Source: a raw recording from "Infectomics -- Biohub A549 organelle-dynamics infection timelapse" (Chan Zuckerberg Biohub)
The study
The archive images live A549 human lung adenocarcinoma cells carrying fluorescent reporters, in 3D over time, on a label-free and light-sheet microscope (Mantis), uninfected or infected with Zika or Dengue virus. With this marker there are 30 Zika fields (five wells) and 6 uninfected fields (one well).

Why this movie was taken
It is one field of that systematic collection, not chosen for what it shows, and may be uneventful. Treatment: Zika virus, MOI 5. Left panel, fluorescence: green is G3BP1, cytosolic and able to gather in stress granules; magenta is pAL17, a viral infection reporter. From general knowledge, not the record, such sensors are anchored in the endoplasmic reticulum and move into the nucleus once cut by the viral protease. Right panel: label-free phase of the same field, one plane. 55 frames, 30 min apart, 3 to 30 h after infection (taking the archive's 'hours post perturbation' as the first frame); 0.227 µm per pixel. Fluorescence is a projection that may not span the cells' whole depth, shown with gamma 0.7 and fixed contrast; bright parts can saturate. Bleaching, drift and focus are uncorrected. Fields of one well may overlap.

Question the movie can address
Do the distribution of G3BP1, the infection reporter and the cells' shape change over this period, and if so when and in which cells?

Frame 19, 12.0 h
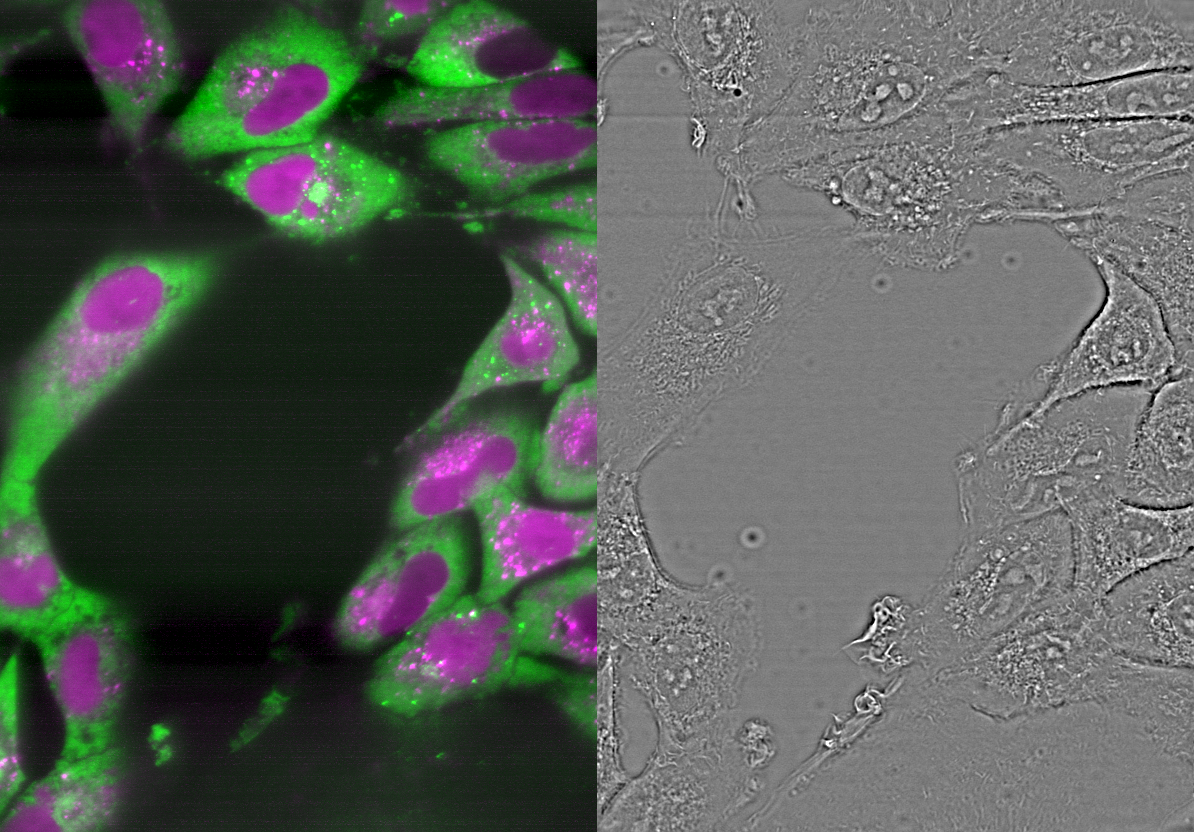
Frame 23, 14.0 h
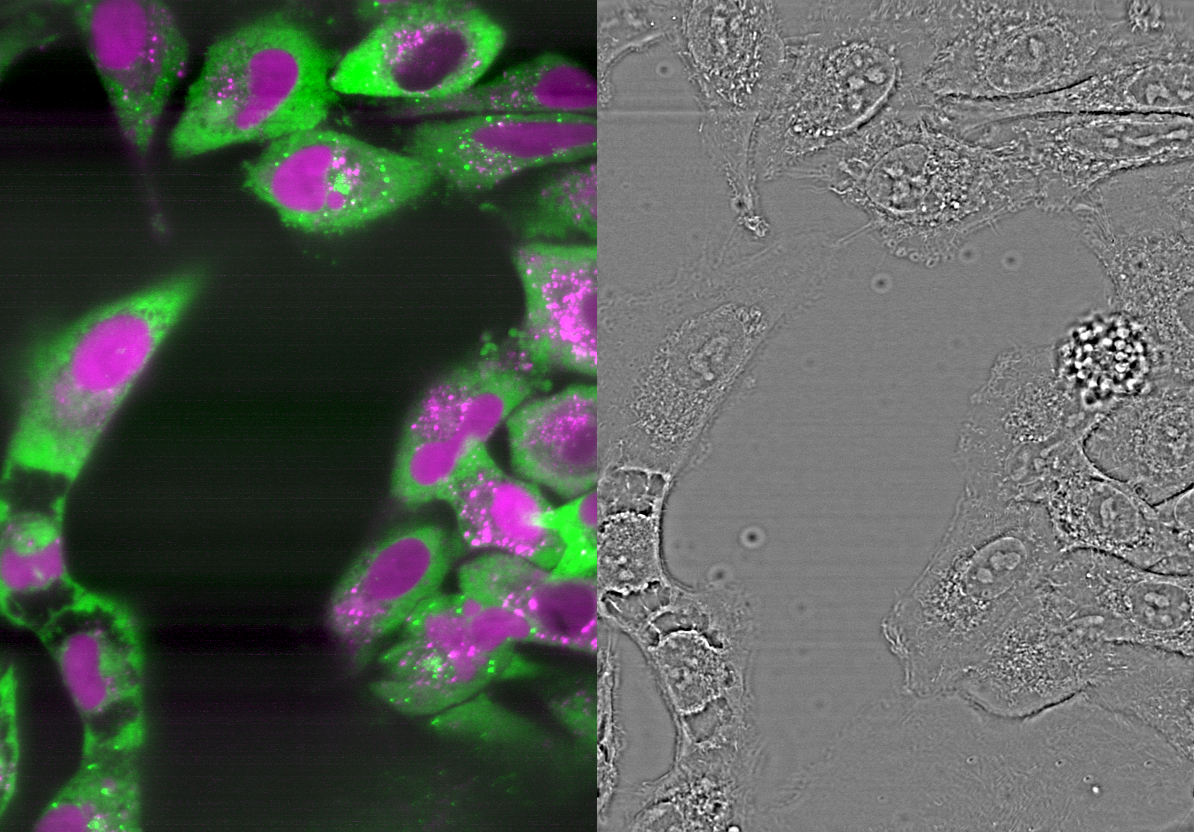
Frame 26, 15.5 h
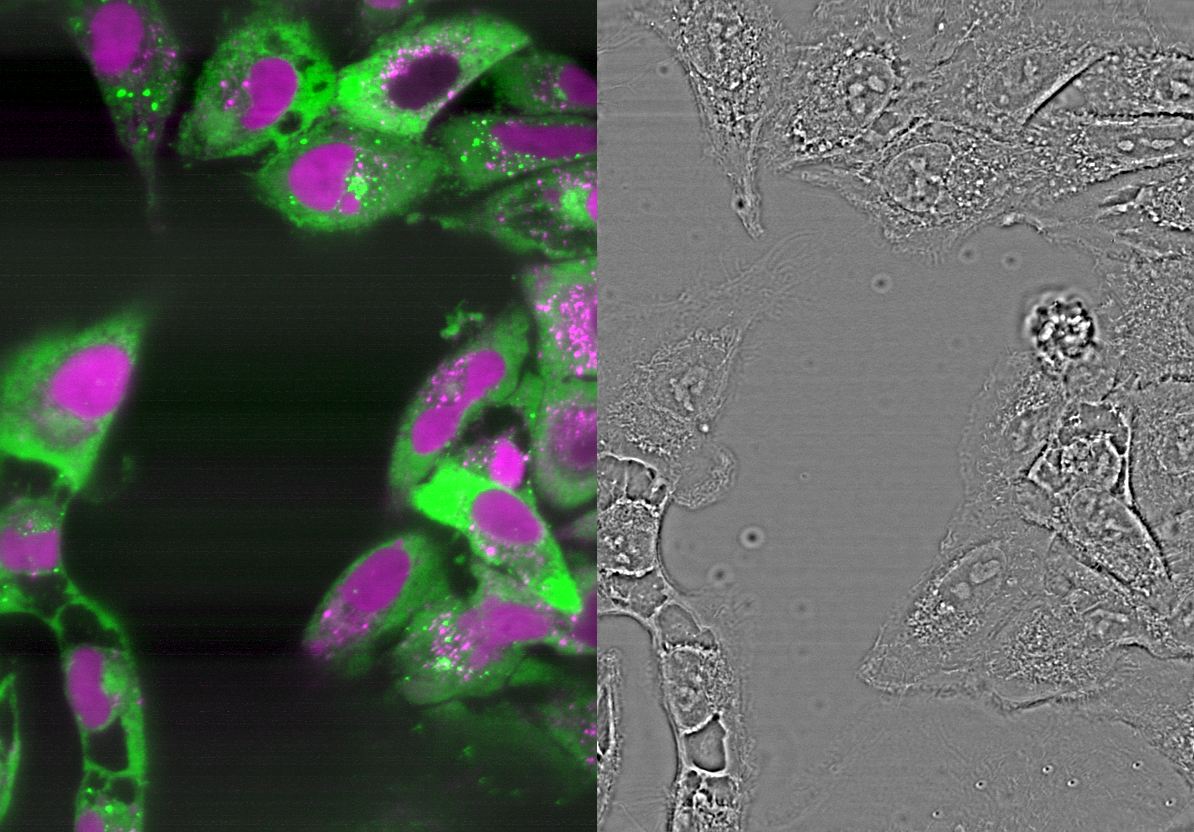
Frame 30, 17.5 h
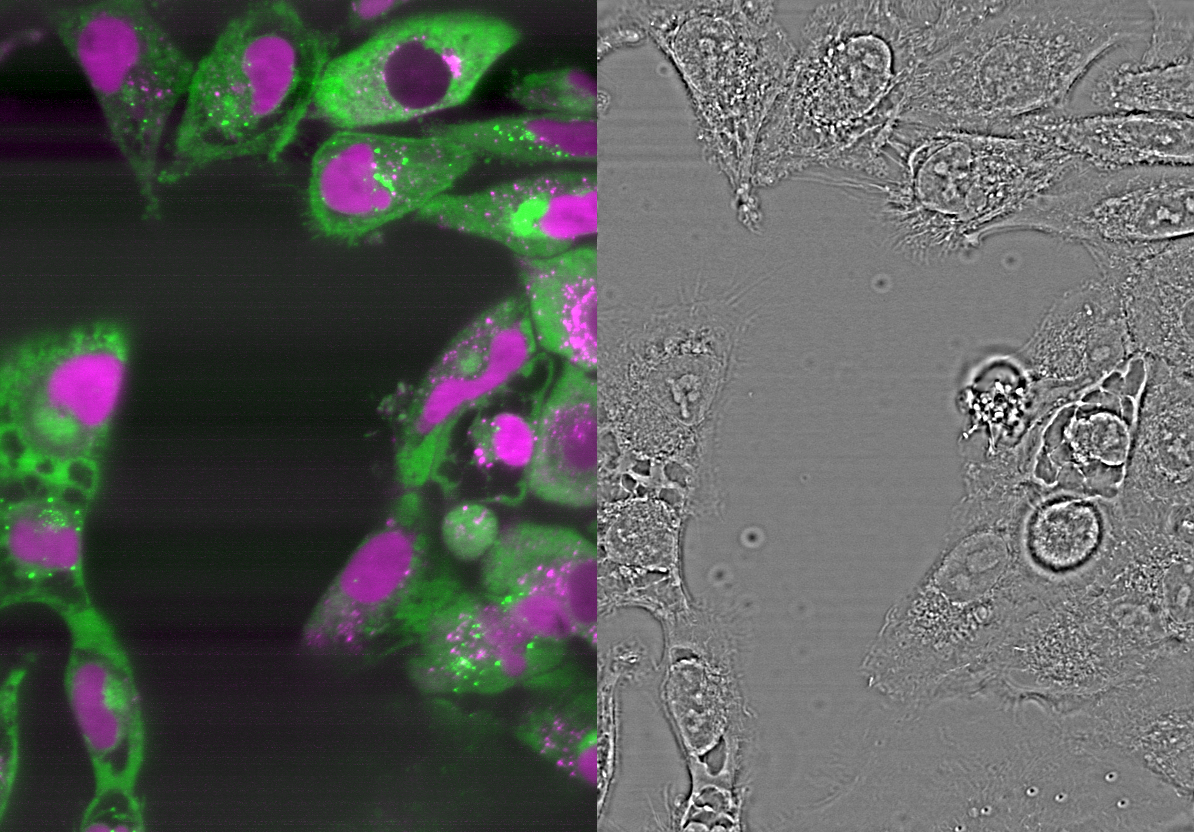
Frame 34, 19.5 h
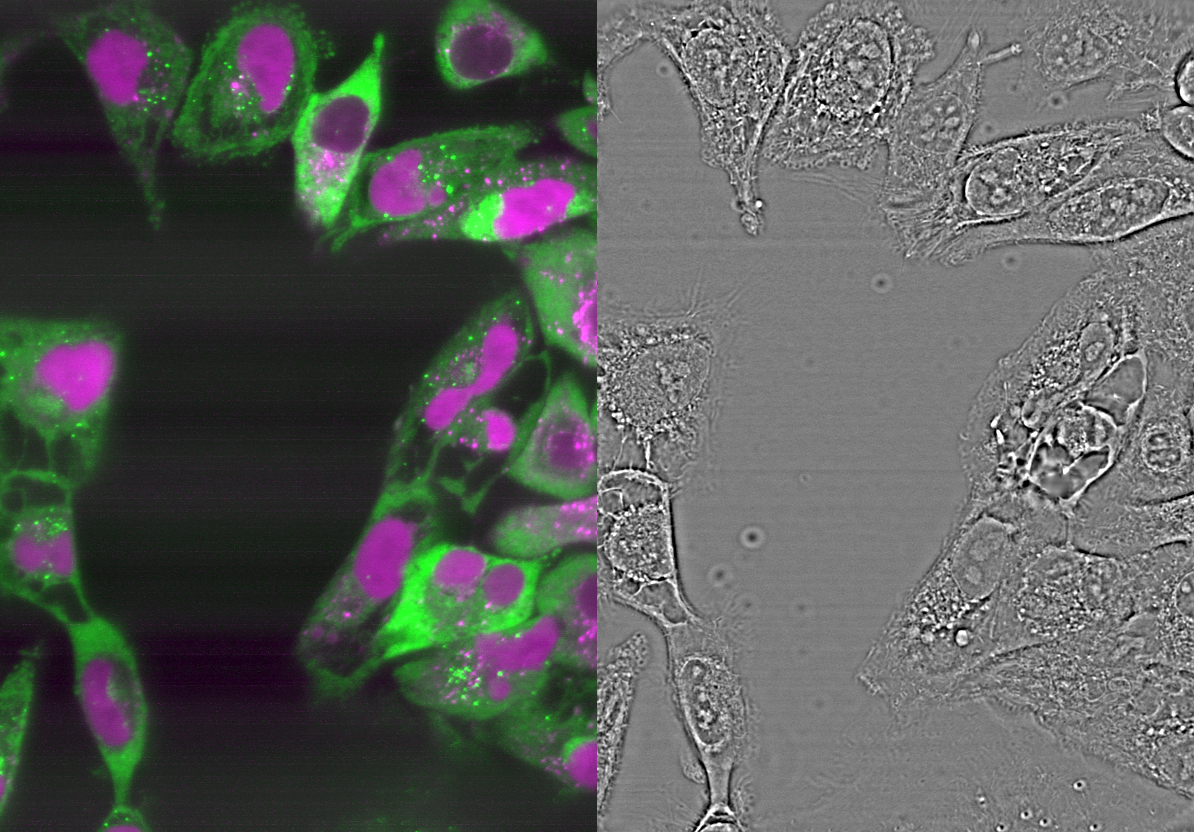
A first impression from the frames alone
Diffuse cytosolic G3BP1 declines in reporter-positive cells but not in pAL17-dark neighbours. Frames: the second cell's cytosol is bright at 11.0 h and clearly dimmer from about 12-14 h onward. Its upper neighbour dims from about 16 h, and the divided daughter becomes one of the dimmest living cells by 20 h. pAL17-dark cells in the same field stay bright or saturated, which argues against bleaching as the sole cause. The granules look too small to hold all the missing signal. Known: virus infection and RNase L activation can shut down host protein synthesis. Inference: G3BP1 may be lost through translation shutoff plus turnover, degradation, or cell spreading and thinning. The notes treat G3BP1 only as redistributed, not as reduced.

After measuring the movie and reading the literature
Some infected cells dim more than uninfected cells
In about half of the tracked Zika-reporter-positive cells the diffuse G3BP1 signal fell by more than 40%, against about one in six uninfected or dark cells, but the difference is not significant once cells of equal starting brightness are compared, so a loss specific to infection remains unproven.

The claim has two halves. That named reporter-positive cells dim is confirmed in 3 of 3. That dark cells do not is not confirmed, and the test that matters most, G3BP1 integrated through the cell volume, cannot be run on these projections. The nearest test that can be run, comparing cells of equal starting brightness, does not support an infection-specific loss (9 of 18 positive against 9 of 26 other tracks lose over 40%, p=0.36).

What is seen: the second cell's integrated green signal falls to 26% between 11.5 and 29 h. Its upper neighbour is near level until 14.5 h, then drops 39% in 2 h as vacuoles and granules appear, while its nuclear pAL17 is steady. The divided daughter falls to 59%. Granules hold only about 5-17% of the signal and outline areas do not grow.

Across four Zika fields, 14 of 29 positive tracks end below 0.6 of their start, against 4 of 18 dark and 8 of 52 uninfected tracks (p=0.002); in tracks of at least 25 frames it is 8 of 10 against 8 of 30. C5 (5/7) and D5 (4/6) carry this; C6 (3/9) is weak and B5 (2/7, against 2/10 dark) shows none. Five positive tracks brighten. Positive cells start brighter (0.34 against 0.22-0.26), and bright uninfected cells also fall, one from 0.55 to 0.23; this confound is why matching matters. Tracks are clustered, one daughter is counted twice through its two lobes, and p values are therefore optimistic.

Could the data handling have made it? Partly. The projection's type and depth are unknown, so flattening or vacuoles pushing cytosol out of the projected slab could lower green without loss of protein. Bleaching is uncorrected and contributes to the shared decline. Saturation is at most about 4% of a cell's pixels. Persistence of nuclear pAL17 in 13 of the 14 falling tracks argues against defocus and rupture, but the nucleus is gaining cleaved reporter and is not a neutral thickness control. In the daughter, whole-outline pAL17 falls nearly as much as green.

Mechanism is untested. Translation shutoff, degradation and reshaping all remain; there is no evidence on RNase L here. No paper accompanies the record. The nearest print result is a modest G3BP1 decrease on blots of Zika-infected Huh7 cells, without a cleavage product (PMC6613768); single-cell timing and heterogeneity in live A549 would be what is left as new. Raw 3D stacks from infected and brightness-matched uninfected cells would settle it.

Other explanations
1) Decline common to all cells plus bright-start selection (about 40% as the whole explanation): for, bright uninfected cells fall as well (one 0.55 to 0.23), and matching removes significance; against, unmatched 14/29 vs 12/70 and long tracks 8/10 vs 8/30, and the upper neighbour's 2 h step. 2) Thinning, vacuolation or focus within a projection of unknown depth: for, the neighbour's step coincides with vacuoles and a fringed edge; against, outline area steady, nuclear pAL17 kept. Open. 3) Gathering into granules: against, puncta share 5-17% without matching rise; deposits outside the projected slab not excluded. 4) Translation shutoff plus turnover: for, flaviviruses repress host translation, DENV also in A549, and the second cell loses both reporters (nuclear pAL17 to 0.50); against, a 39% loss in 2 h would need very fast turnover. Untested. 5) Degradation or cleavage: modest G3BP1 decrease on blots of ZIKV-infected Huh7, no cleavage product. Untested. RNase L: no evidence in this movie.

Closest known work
Nearest: PMC6613768 (opened, passages read). ZIKV in Huh7, MOI 1 and 5, 1-3 days, Western blot: 'modest decrease in G3BP1 levels', no cleavage product, degradation named as one possibility; its abstract states abundance unchanged. Same: virus, protein, direction. Left as new here, if true: single-cell timing in live A549, heterogeneity (14/29 tracks), and fall while the nuclear reporter persists. PMC5225315 (opened, passages): DENV and ZIKV repress host translation, DENV also in A549; no G3BP1 level in the passages read. PMC10830107 (opened, passages): G3BP1 condensates and RNase L bodies in A549; no diffuse loss in the passages read. PMC7307175 (opened, passages): RNase L and antiviral granules; no level change in the passages. PMC10385720 and PMC3966871 (opened, word search only): no match for G3BP1 / G3BP.

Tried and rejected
Went against the reading: matched comparisons (p=0.36; 0.80); end brightness p=0.57; B5 shows no excess; 5/29 positive tracks brighten; integrated pAL17 in the daughter's outline fell 36% (2638 to 1681, f21-f54), close to the 41% fall of green, so by that measure the loss is not selective, although its two nuclear lobes keep 0.84-0.86; the second cell loses pAL17 too. Steep-step test: 4/29 vs 0/70, p=0.006, cutoff chosen afterwards; without two doubtful tracks (C6 recovers, D5 ends on a different-looking cell) 2/27 vs 0/70, p=0.075, so dropped as evidence. Fixed annuli at hand-placed points are noisy: they give low early values for the second cell and upper neighbour (0.17-0.25) against higher ring values; support only. Automatic nucleus outlines miss many nuclei in dense fields. Pooled time bins had positives dimmer late in C5, D5, C6 but brighter in B5. Granule redistribution rejected as sufficient.

